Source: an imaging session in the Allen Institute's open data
# First sight: inhibitory cells of visual cortex meet eight unfamiliar pictures

For the inhibitory neurons near the surface of this mouse's visual cortex, the strongest effect of a new picture was spent after one showing of about ten seconds. When a picture appeared for the first time, they answered nearly three times as strongly as they would for the rest of the hour. When it came back, usually a minute or more later, the excess had gone. Inhibitory cells only 50 to 100 µm deeper made much less of the distinction.

A second change took about twenty minutes: cells across the population became more active when a picture failed to arrive on time, a habit usually reported for long-familiar images. A third change, a fading of visual responses over the hour, looked like habituation but followed how much the animal fidgeted. One patch of cortex thus showed three ways of changing with time, and only the first clearly depended on the history of a particular picture.

## The cells and the hour

Cortical inhibition comes from several families of neuron. Parvalbumin (PV) cells inhibit the cell bodies of excitatory neurons, and somatostatin (SST) cells inhibit their dendrites. VIP cells mainly inhibit SST cells, and so can release excitatory neurons from inhibition. Layer 1 has its own interneurons, which sit among axons arriving from distant areas. PV and SST cells become more common with depth, while VIP cells are concentrated in upper layer 2/3.

In this five-month-old male mouse, the calcium indicator jGCaMP8s was expressed in inhibitory neurons of all families. They cannot be told apart here, so every family name attached to a result below is a guess. Eight planes in primary visual cortex, each 400 µm wide, were imaged about 11 times a second at depths from 42 to 282 µm. They reach from layer 1 to roughly the bottom of layer 2/3. This account follows 290 cells away from the edges of the field: 183 "upper" cells at 42–172 µm and 107 "deeper" cells at 222–282 µm. Activity is given as the percentage change in a cell's fluorescence (ΔF/F). A response is the rise from just before a flash to 0.1–0.35 s after its onset.

The mouse watched a natural picture flash for a quarter of a second every three quarters of a second, and earned water by licking when the picture changed. There were 315 changes, the first five with free water, and 179 flashes were left out without warning. Five minutes of grey screen came before and after, and a film closed the session. By the training schedule, this was the animal's first day with these eight pictures, after learning the task on another set.

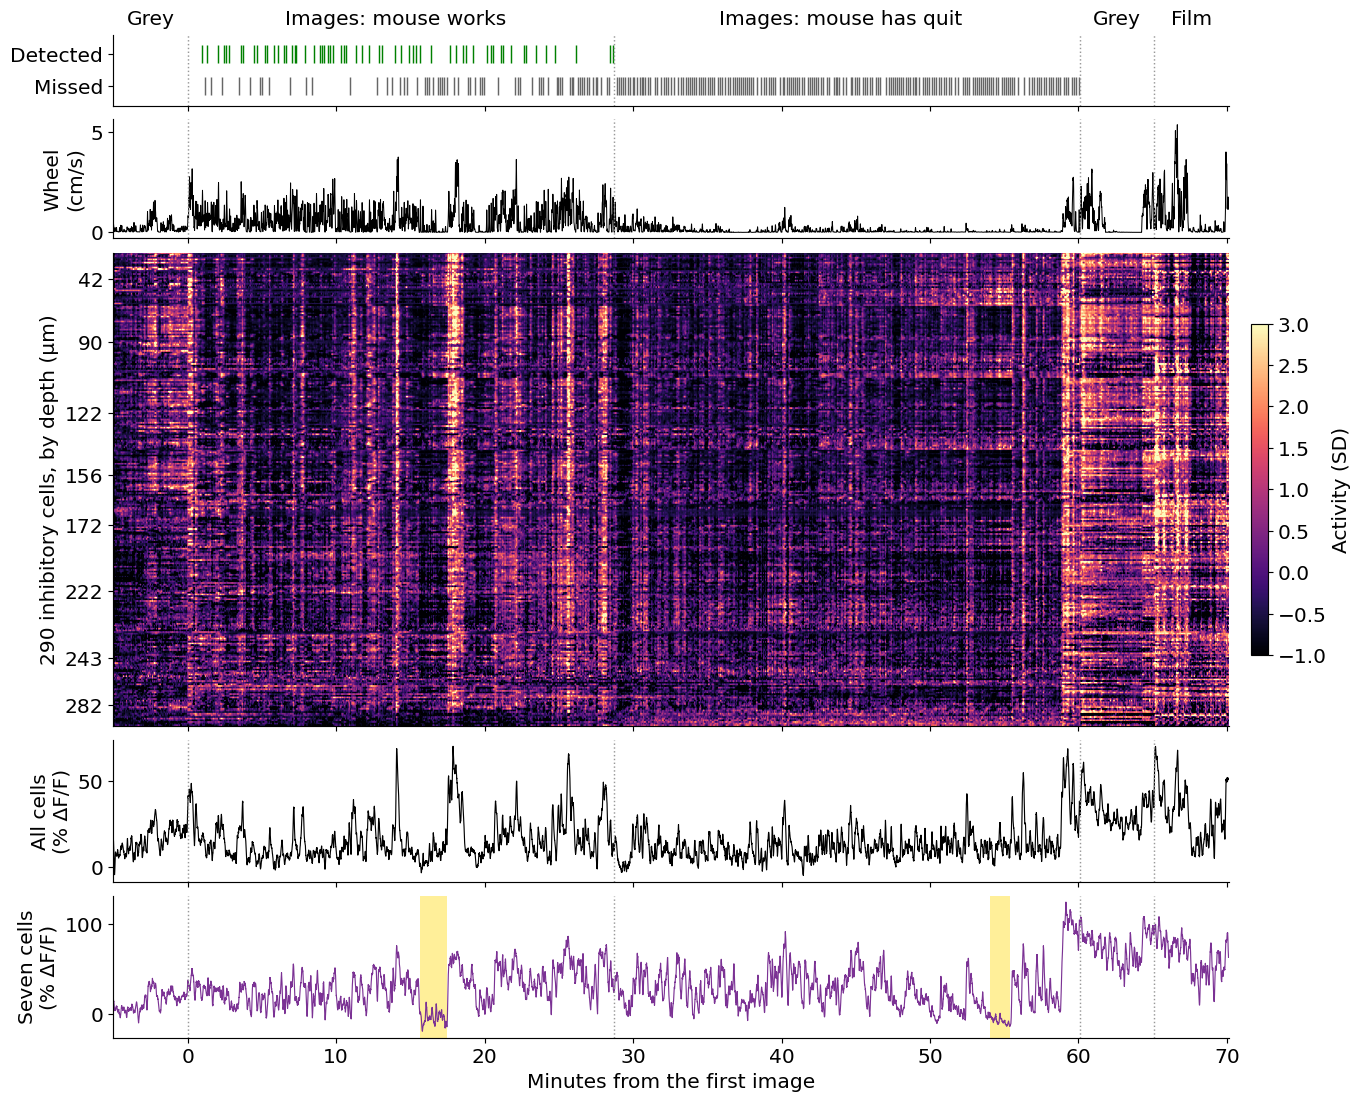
The overview shows the behaviour above and the cells below. The mouse worked for 29 minutes, detecting 61 of 125 changes, about half, while licking at only 8% of unchanged pictures. Then it quit and let the remaining 185 changes pass. It never really ran. Its net travel in the hour was 3.4 m, so wheel motion here means shuffling and rocking. After half an hour of near stillness, it stirred again for the last minute of pictures.

The bright vertical stripes are surges that recruited most of the inhibitory population at once. A single shared signal of this kind accounted for 37% of the variation in the cells' activity.

## Upper cells mark the first sight of a picture

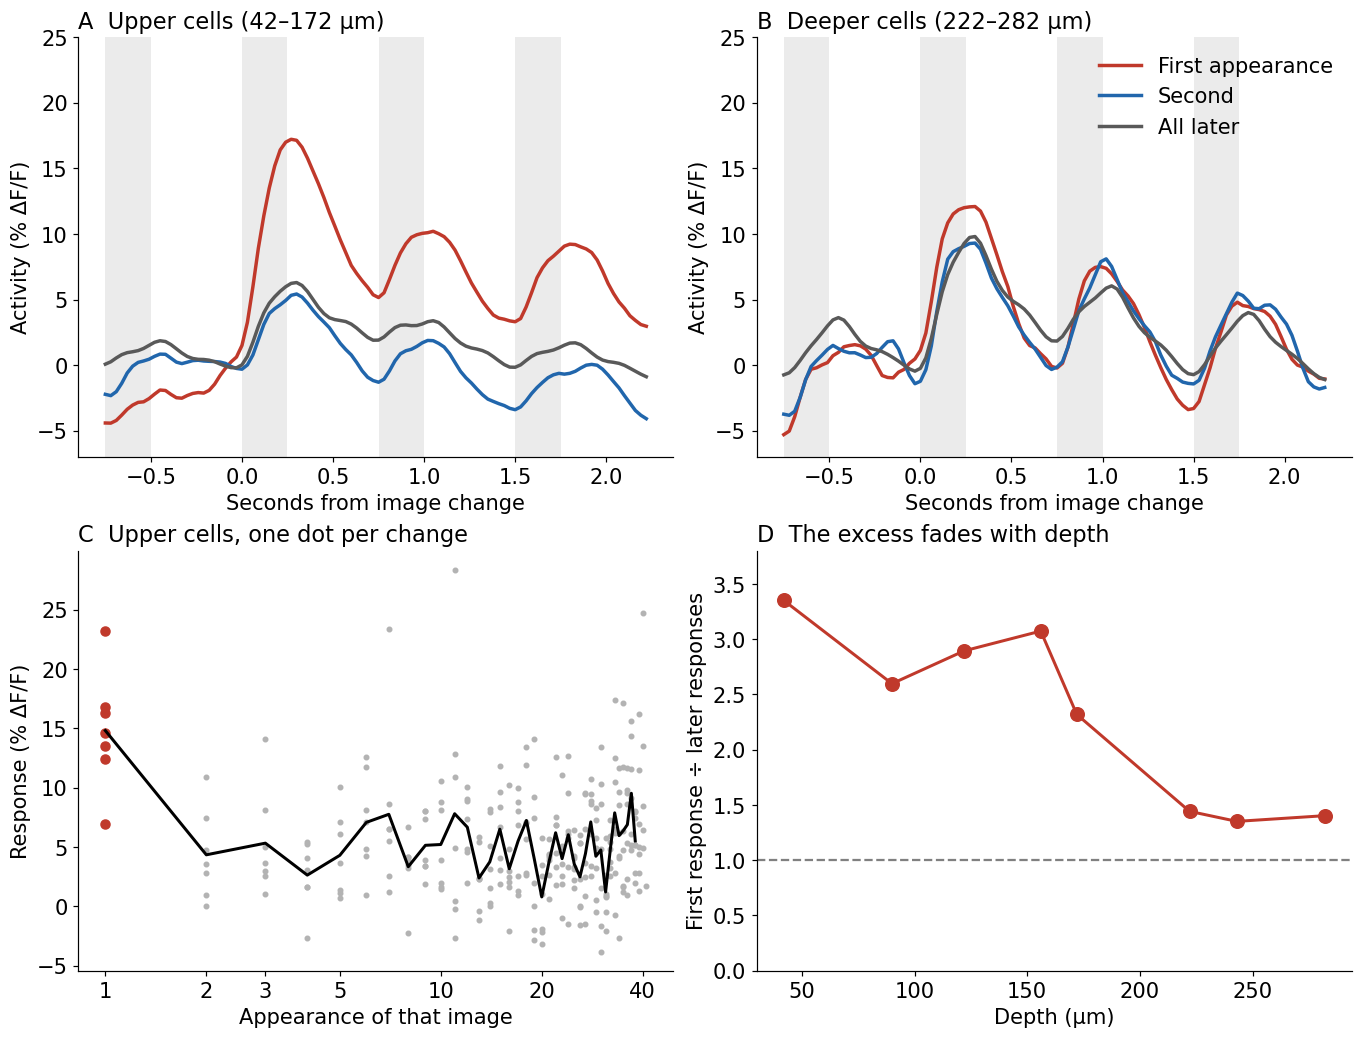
Seven pictures made their first appearance as a change, all within the opening three minutes. The eighth began the sequence. Upper cells answered those seven first appearances with a mean response of 14.8%. They gave 4.3% to the second appearances, and 5.2% across all later ones (A; grey bands mark flashes). There was no gradual decline across appearances. One run of 11 to 20 flashes, lasting 8 to 15 seconds, took the response to its level for the rest of the hour (C). No long-familiar pictures were shown, so that level may itself still be raised by novelty.

The excess was widespread, appearing in 92% of upper cells, and it depended on depth (B, D). First responses were 3.4 times later ones in layer 1, and 2.3 to 3.1 times between 90 and 172 µm. In each of the three deeper planes the factor was about 1.4. Deeper cells gave 11.0% at first and 7.9% thereafter, so on ordinary changes they were the stronger responders. At first sight the order reversed, largely because layer 1 cells reached about 25%.

Seven events are few, but none of 20,000 random sets of later appearances of the same pictures matched the upper cells' first responses. Being early in the session was not enough, since other changes in the same three minutes drew ordinary responses. Four first appearances came with free water, but the three without it gave 18%, against 6% on later detected changes. Nor did the excess return with rest. Pictures that came back after more than three minutes' absence drew only 6.2%. The trace left by the first encounter therefore lasted minutes at least.

Arousal is a closer rival. Later changes accompanied by three times as much wheel motion drew 8.9% from upper cells, well short of first sight. But in the mouse's restless final minute they drew 11.4%. The cells most boosted by a first appearance also tended to be those most boosted by movement (rank correlation 0.42). Movement, however, added about as much to deeper cells' responses as to upper ones, whereas first sight favoured the upper cells.

My guess is that first sight and arousal reach these cells by partly shared routes. Layer 1 is a main target of top-down input, and its interneurons are known to change their responses with learning (Abs and colleagues, 2018, in auditory cortex). A circuit that recognises pictures could send a brief alerting signal to the top of cortex whenever recognition fails. Deeper cells, closer to the input ascending from the eye, would feel less of it. The memory itself need not lie in the cells recorded here.

## A gap in the pictures divides the population

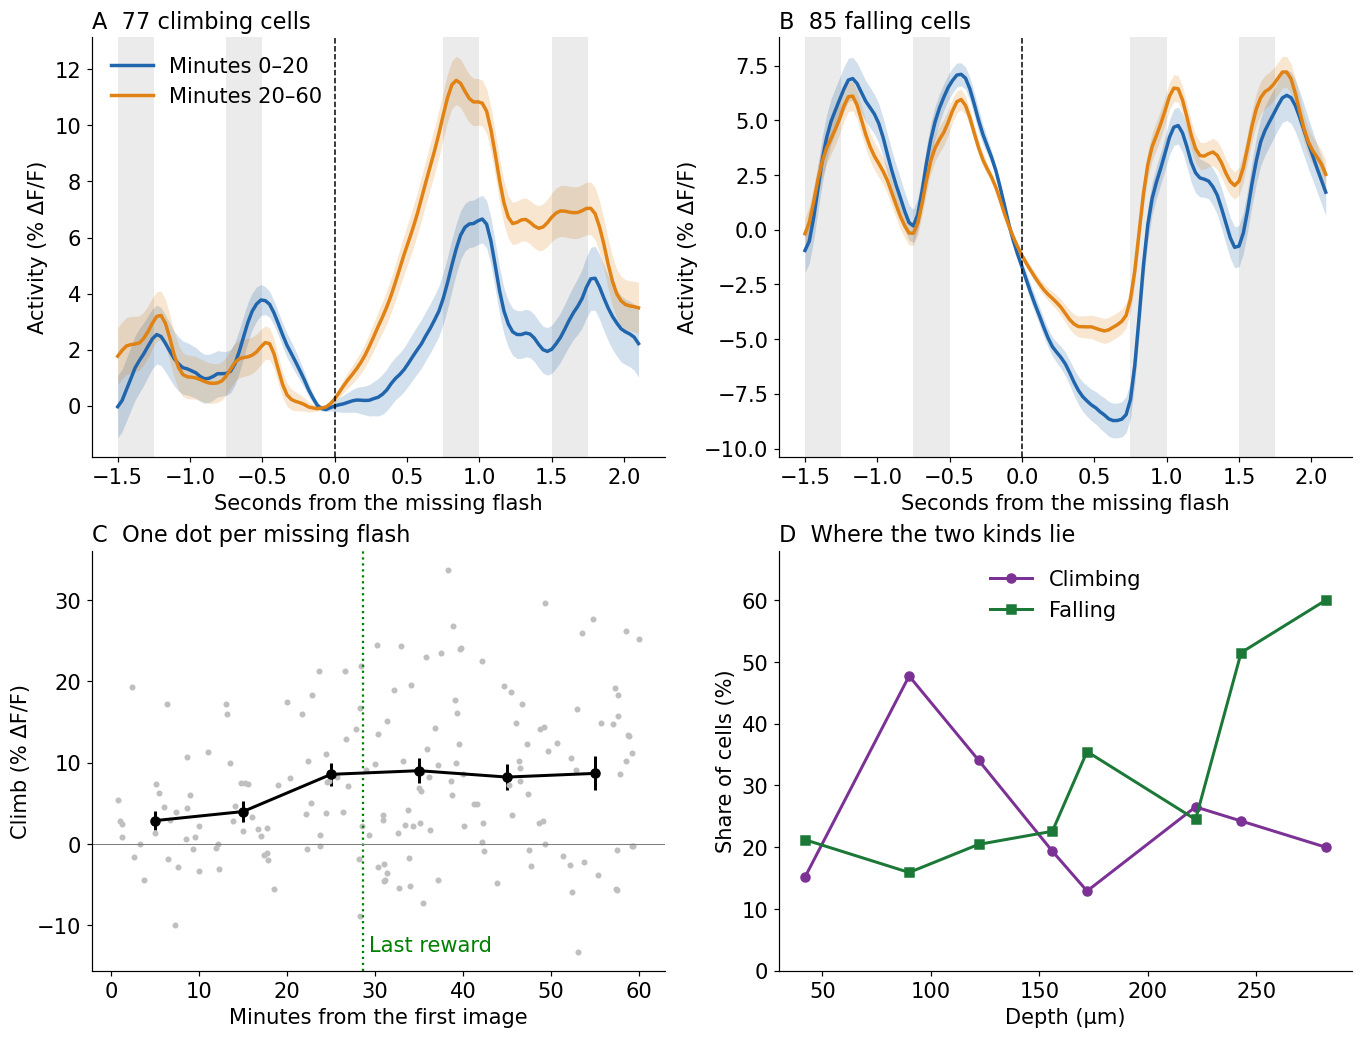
When a flash was left out, 77 cells (27%) climbed in activity through the gap and 85 (29%) fell (A, B). These were stable traits: the cells' behaviour on one half of the gaps predicted the other half with a correlation of 0.92. Randomly chosen moments produced no such cells.

The two kinds overlapped in depth but had different centres (D). Climbing cells made up 41% of those at 90–122 µm and only 15% of those in layer 1. Falling cells made up 55% of the two deepest planes. Those planes also followed the ordinary flashes best, with responses of 4.2% against 1.0% at 90–156 µm. A falling cell is most simply one that the pictures drive, and whose calcium drains away when they stop.

Climbing cells appear to prefer a blank screen. Of these, 71% were more active during the plain grey before the task than during its early minutes, compared with 26% of falling cells, though cells of neither kind shared the preference just as often. The end of the pictures set the climbers apart more clearly. In the first five seconds of grey, the median climbing cell gained 16 percentage points, the median falling cell lost 7 and the rest gained 3. And once the climb was well developed, the cells' estimated firing began to rise before the missing flash was due, when nothing unexpected had yet happened.

This fits release from suppression better than surprise. VIP cells in this cortex favour weak stimuli and are suppressed by high contrast, in opposition to SST cells (Millman and colleagues, 2020). Electrical recordings in the same task show firing that ramps through the gap with no break at the expected moment (Nitzan and Buzsáki, 2025). Probably each picture recruits inhibition onto the climbing cells, many of them VIP cells, and a gap gives them longer to recover. Suppression cannot be their whole input, however, because 57 of the 77 also showed a brief rise at ordinary flashes.

## The climb grows within twenty minutes

Earlier work found that VIP cells ramp during gaps among familiar pictures, but show little such activity among new ones (Garrett and colleagues, 2020). That comparison was between sessions. Here something like the transition took place within one.

During the first twenty minutes, the most reliable climbing cells rose by 3.4% in a gap. Afterwards they rose by 8.7%, and that level held to the end (C in the figure above). Only 13 cells climbed reliably in the 48 early gaps, against about 50 in equally large samples of later gaps. The population's behaviour shifted most clearly near minute 19, by more than shuffled orderings of the gaps would produce (p = 0.001).

The shift did not wait for the mouse to quit. Between minutes 20 and 29, while it was still collecting rewards, the climb had already reached 8.8%. Nor was the climb a by-product of a startled movement, since it was nearly as large in late gaps when the wheel stayed still.

Two observations limit the interpretation. First, the shift was not confined to climbing cells. In all, 89% of cells moved upward, by an average of 4 to 5 points whether they climbed, fell or did neither, so that falling cells fell only half as far as before (B). That suggests a change in drive to the whole network. Second, the mouse was already losing interest, its detection rate dropping from 57% before minute 20 to 33% in the next nine minutes. The early gaps in which it sat still were too few to settle the matter.

Growing familiarity could strengthen the inhibition that each picture recruits, and with it the rebound that follows, although Nitzan and Buzsáki found steeper ramps after novel pictures in mixed populations of neurons. Waning motivation could produce the same time course, and this session cannot separate the two.

## A shuffle of the feet doubles or triples the visual response

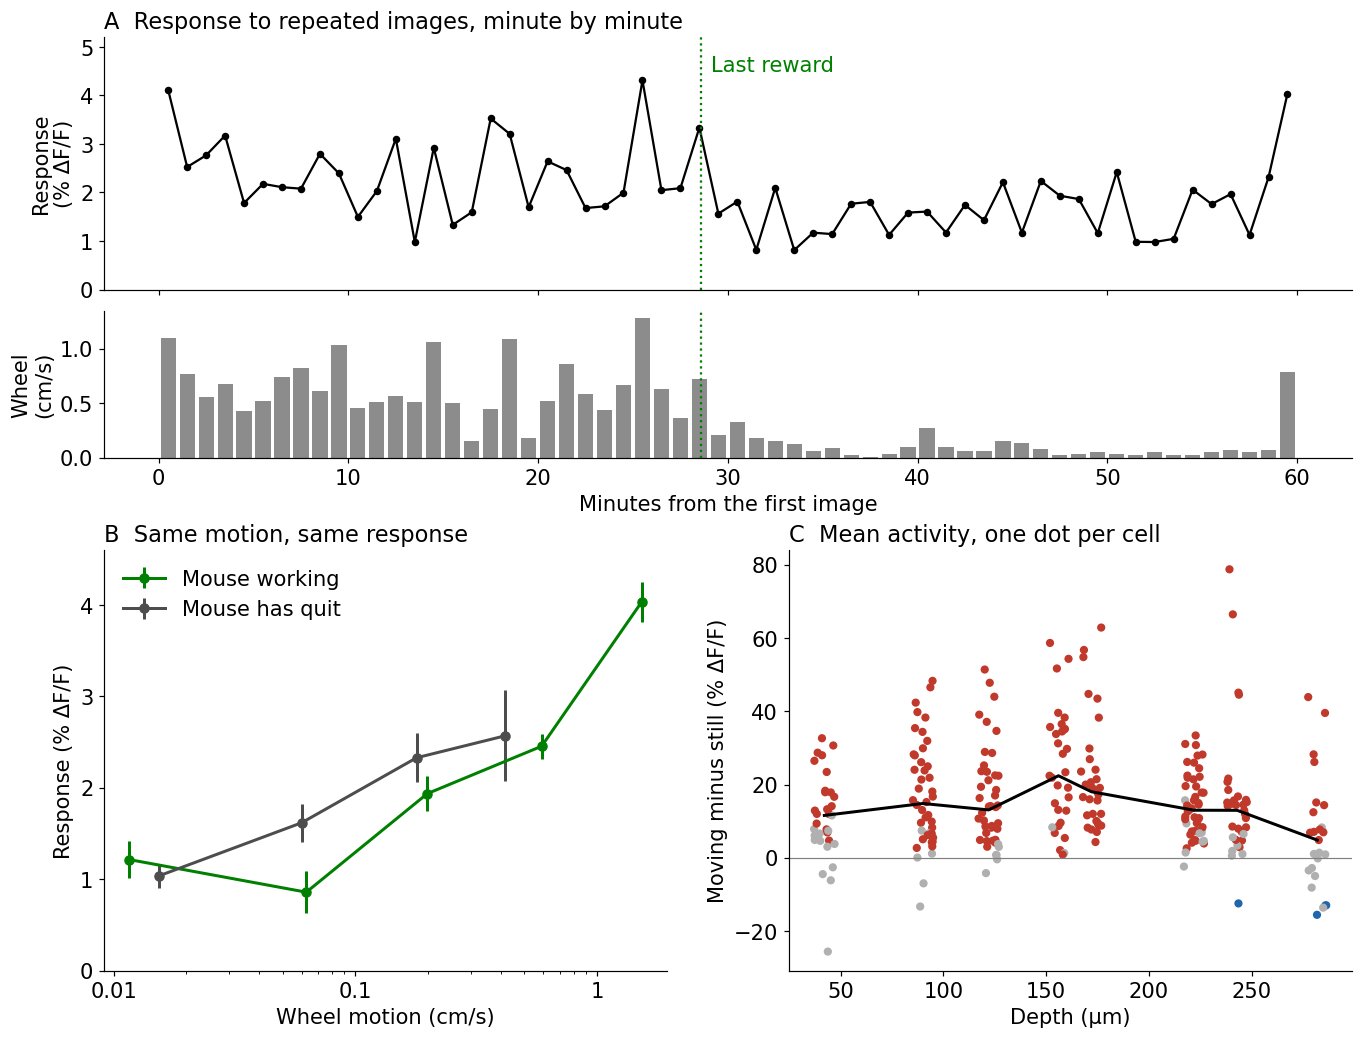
Running is known to raise the activity of VIP, SST and PV cells during visual stimulation (Pakan and colleagues, 2016). In this mouse, far less than running was enough. When the wheel moved faster than 1 cm/s in either direction, mean activity was 26%, against 10% in stillness.

Of the 290 cells, 234 were reliably more active with movement (red in C) and four less so (blue), about as few as chance would give. Individual cells ranged from no gain to nearly 80 percentage points, with a median of 13. The effect was greatest at 156–172 µm and weakest in the deepest plane, where only 48% of cells showed it. Most cells (79%) also rose with movement on a blank screen, so they did not need a picture to do so.

Movement around a repeated flash also enlarged the response to it, from 1.2% to 4.1%. Some of that is probably the surge that comes with the shuffle itself: counting only movement in the second before the flash, the response went from 1.7% to 3.1%. The gain was the same at both depths, with upper cells going from 0.7% to 3.6% and deeper cells from 2.1% to 5.0%. Upper cells simply started lower, and in a still mouse they barely registered a repeated picture.

The wheel is probably a marker of arousal more than a cause. At the final stirring, the population surged with the faintest tremor of the wheel, about seven seconds before the first real shuffle. Acetylcholine and noradrenaline inputs to cortex follow arousal even when a mouse is stationary (Reimer and colleagues, 2016). Interneuron types that are more active in arousal also carry more excitatory acetylcholine receptors and send more axon into layer 1 (Bugeon and colleagues, 2022). Such inputs could lift many cells at once, but no pupil or transmitter measurement was available to test this.

## The fading over the hour is reversible

Responses to repeated pictures averaged 2.4% while the mouse worked and 1.5% after it quit, a fall of about a third. With new pictures shown hundreds of times each, habituation would be the natural explanation.

The cells contradict it. When the wheel was still, they gave 1.1% during the working period and 1.2% afterwards. At matched amounts of motion, late responses were about as large as early ones or larger (B in the figure above). From minute to minute the response followed wheel motion with a correlation of 0.71 (A). Most tellingly, when the mouse stirred at the end, the response returned to about 4%, matching the very first minute.

An hour of exposure had not worn down the cells' capacity to respond. What declined was most likely the arousal-related drive that amplifies their visual input. Task engagement added nothing detectable to this response beyond the movement that came with it.

## Changes still register after the mouse quits

On the scale of seconds, adaptation was strong. A changed picture drew a larger response than the preceding repeat in 249 cells (86%), and a smaller one in none. The mean response dropped from 6.5% on the first flash to 1.8% on the second and then stayed near that level. Lingering calcium exaggerates this drop, and estimated firing fell by about half. A single missing flash restored the next response to 4.9%. This is what one would expect if picture-specific inputs weaken with use and recover over a second or so.

The change signal survived the end of the mouse's participation. The extra response to a change was 4.8 percentage points while it worked and 4.4 after it quit. The pattern across cells identified which of the eight pictures had just appeared about 99% of the time in both periods. Something was lost, though: single changes could be told from repeats 89% of the time before quitting and 77% after. Even so, the 185 consecutive misses cannot be blamed on the pictures failing to reach this cortex.

Detected changes drew somewhat larger responses than missed ones during the working period, 7.8% against 5.7%, but that difference was no longer reliable once picture and movement were allowed for. The pictures were far from equal. One was the best stimulus for 43% of all cells, as might happen if neighbouring interneurons pool the same local excitation. It was also the picture most often detected, 14 times in 17. Stronger responses went loosely with better detection (correlation 0.6), but eight pictures are too few to establish a link, and the least detected, caught once in 15, drew an average response.

## Seven cells that fall quiet together

Seven cells, scattered across the field between 122 and 243 µm, stood out for their long silences. They appear in the bottom trace of the first figure. Six of them dipped during flashes, which only 21 cells in the whole population did. They were active most of the time, rising and falling together.

In two striking episodes, shaded yellow, they shut down: for 110 seconds near minute 16 and for 80 seconds near minute 54. In the first, their activity dropped from 35% to just below its resting baseline, while the other cells went from 16% to 8%. They then switched back on within seconds. The mouse was unusually still during that episode and detected only two of ten changes.

They may be cells that depend on a steady arousal signal and drop out in drowsiness. They were picked out after the fact, however, and are the extreme of a continuum, since about three quarters of all cells ran below their average in each episode. Across the working period their activity did not predict whether the next change would be detected.

Two of the seven were the strongest climbers in the recording, rising by 25% and 20% in a gap. Unlike most climbing cells, they did so at full strength in the first twenty minutes. Whatever held the early climb down elsewhere spared them.

At the opposite extreme, one cell at 243 µm answered each repeated flash with 18%, more than ten times the median, and gained no mean activity from movement. It was dominated by visual input, as a PV cell strongly driven from layer 4 might be.

## What this suggests

In this one mouse, a quarter of a millimetre of cortex held inhibition with two different emphases. Deeper cells followed the pictures more faithfully, and more of them fell when a flash was missing. Upper cells responded weakly to repeats but strongly to a picture never seen before. Other influences cut across the divide: movement lifted cells at every depth, and about a quarter of each group climbed when the screen stayed blank.

Excitatory neurons were not recorded, so the net effect on cortical output is unknown. If the upper cells that fire at first sight mostly inhibit other interneurons, they would open a brief window of heightened excitation, when there is most to learn about a picture. If they mostly inhibit dendrites, they would restrain top-down input at that moment. Knowing the molecular identity of these cells would help to decide between the two.

